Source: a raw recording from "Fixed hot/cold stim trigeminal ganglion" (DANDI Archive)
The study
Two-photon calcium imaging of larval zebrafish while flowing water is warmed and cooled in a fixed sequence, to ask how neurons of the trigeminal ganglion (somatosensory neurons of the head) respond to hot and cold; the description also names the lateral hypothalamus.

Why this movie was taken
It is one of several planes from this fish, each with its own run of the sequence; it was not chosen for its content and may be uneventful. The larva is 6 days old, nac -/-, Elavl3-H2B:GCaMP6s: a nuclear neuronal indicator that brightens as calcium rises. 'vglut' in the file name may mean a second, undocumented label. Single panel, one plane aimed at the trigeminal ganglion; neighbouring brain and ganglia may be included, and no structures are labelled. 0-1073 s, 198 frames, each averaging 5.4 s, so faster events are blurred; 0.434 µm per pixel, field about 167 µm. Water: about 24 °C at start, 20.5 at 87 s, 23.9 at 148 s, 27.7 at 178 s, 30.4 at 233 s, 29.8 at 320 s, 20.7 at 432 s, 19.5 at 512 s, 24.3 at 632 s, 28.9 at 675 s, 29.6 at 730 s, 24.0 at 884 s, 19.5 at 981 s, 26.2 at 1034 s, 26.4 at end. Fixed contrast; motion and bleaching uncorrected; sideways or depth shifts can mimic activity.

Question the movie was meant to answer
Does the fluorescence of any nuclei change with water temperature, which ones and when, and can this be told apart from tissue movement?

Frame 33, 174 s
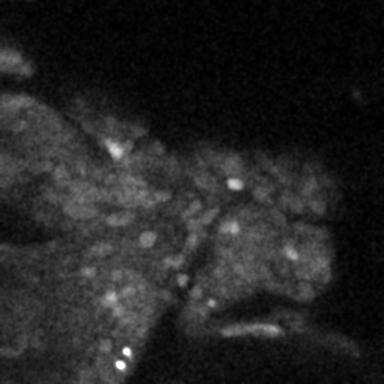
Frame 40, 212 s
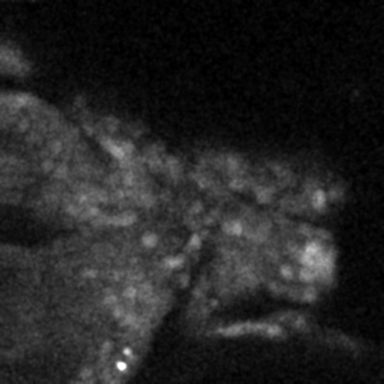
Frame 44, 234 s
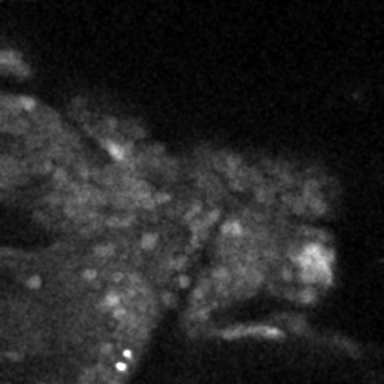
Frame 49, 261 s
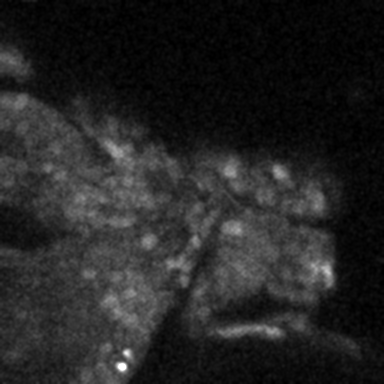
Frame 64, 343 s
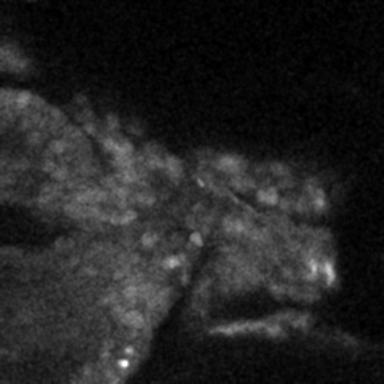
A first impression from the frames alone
A whole block of cells and one detached nucleus brighten together in every warming. Seen: the patch and the small nucleus light up together at 180, 212 (weaker), 664-670 and 1068-1073 s. Nuclei along the cleft, the near-edge nucleus and the brain landmarks change little across the main onsets. The notes also record a rise at 158 s and alternating bursts to 251 s. The block stays without a mass flare through the coldest water, with only a partial flare near 871 s in cooling. Known: nuclear GCaMP6s brightens with sustained calcium entry. Inference: synchrony within a block is unexpected if sensory neurons respond independently according to their own thresholds. It could mean a shared peripheral target, coupling, reafference from attempted swims, or a non-trigeminal population. Some one-frame falls are fast for nuclear GCaMP6s, so a local twitch at this free end remains possible.

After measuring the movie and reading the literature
Clustered head sensory neurons burst together in warmth
In one larval zebrafish recorded at four depths, a tight group of head-ganglion nuclei, with one nucleus set slightly apart, flashed together in brief bursts, 83 of 86 burst frames falling above 25 °C; a similar group appeared in one other fish, and what drives the bursts is untested.

The observation holds, with the wording narrowed. At the end of the oval cluster away from the brain, a block of nuclei and one nucleus beside it brighten together, more than doubling at the largest bursts. The detached nucleus follows the block at 0.91, and still does once the ring of tissue around it is subtracted. The near-edge nucleus, mid-oval, cold-active strip and brain do not follow. Participation is graded rather than all or none (4 to 14 of 19 burst frames per peak).

'Every warming' is wrong; being above about 25 °C is what counts. In four runs of fish 59, 83 of 86 burst frames lie there and 1 of 312 frames below 24 °C has one; no rise within the cold range gives any. Matched discs elsewhere in the same movies have only 188 of 554 burst frames in warmth. Fish 98 has a similar block with a separate nucleus, 15 of 17 burst frames above 25 °C, but other cells in that fish are mostly warm-active too, so gating is not special there. Fish 79 is weak. The group is therefore clear in two of three fish.

Depth movement is unlikely: no plane shows the block bright at rest. Averaging over 5.4 s may make separate events look simultaneous, and some blur surrounds the group, but neither would pick out one patch and a detached nucleus only when warm.

The cause is untested. Sensory neurons reading a smooth, repeated temperature path should burst at similar moments in each run. Across the four runs alignment is marginal in the first warm period (p=0.049) and absent in the second (p=0.28), and one large plane-0 burst falls during cooling. That leans towards events made by the fish, such as attempted swims, that become likely in warmth and are felt by afferents sharing a target. Yet brain displacement is raised at bursts in only four of six movies, one surviving correction, and a stricter jitter measure does not support it. Since bursts are also rarer in cooling than in warming, adapting heat sensors remain a serious rival. I put reafference at about 45% and heat sensing at about 30%.

The anterior lateral line ganglion adjoins the trigeminal ganglion, and self-motion spares some lateral line hair cells, which makes that ganglion a candidate; no label shows it. The nearest paper I opened, PMC10423815, has no temperature stimulus. I found no print report of such a block, but no source paper is linked and the main heat-circuit paper could not be opened. Tail recording, a paralysed fish and a lateral line label would decide.

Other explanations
(1) Heat-sensing neurons with similar thresholds that fire and adapt: about 30%. For: gating by warmth, more in rising (35 of 87) and flat (43 of 161) than falling (5 of 108) warm frames, weak alignment in the first warm period. Against: no reliable alignment in the second, an approximately 200% plane-0 burst at 801 s during cooling, and near-unison within the group. (2) Coupling or central drive: about 12%, untested. (3) Flow or valve pulses: about 5%; flow not recorded, weak timing alignment. (4) Depth shift or twitch of the free end: about 3%. In five movies the quiet maximum stays far below the burst maximum (0.307/0.661, 0.507/0.981, 0.254/0.600, 0.173/0.392, 0.119/0.640). Plane spacing is unknown, so this is strong but not complete. (5) Something else: about 5%. Fast one-frame falls (median 14% remaining) do not need motion: some isolated nuclei fall to 4-8%, although the median of other nuclei is 63%.

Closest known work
Nearest opened: PMC10423815 (passages read), calcium imaging of anterior lateral line, trigeminal and auditory neurons in the larval head. Same: the two adjoining ganglia imaged together. Differs: touch and water jets, no temperature, only two lateral line neurons clearly answered a jet. Left as new: a local group bursting in unison, gated by warmth. PMC6947483 (passages read): swimming suppresses lateral line hair cells of one polarity through efferents, sparing others; posterior line, fictive swimming, no ganglion bursts. PMC5985529 (heat-evoked swimming circuit): tried, not openable, so its ganglion results are unchecked. PMC4569702: abstract opening only.

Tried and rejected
Depth shift: bright block not found at rest in any plane of fish 59 or in fish 98. Halo: detached nucleus still follows after ring subtraction, though the ring carries signal too. Fast falls as proof of motion: not needed, some isolated nuclei fall as fast. Strict stimulus locking: marginal in one warm period, absent in the other. First movement test against all warm frames could be inflated by warming drift; the local test is relied on and is mixed. Control discs: bursty cells are common elsewhere (up to 26 burst frames), but in fish 59 mostly outside warmth. Processing: the 5.4 s average of 13 raw frames can merge separate events up to a few seconds apart and so exaggerates synchrony; it cannot confine events to one patch or to warmth. 1.2 px smoothing mixes touching nuclei but not the detached one. Projection: single plane, none. Excerpting: the whole run except two raw frames. Saturation is confined to few pixels.

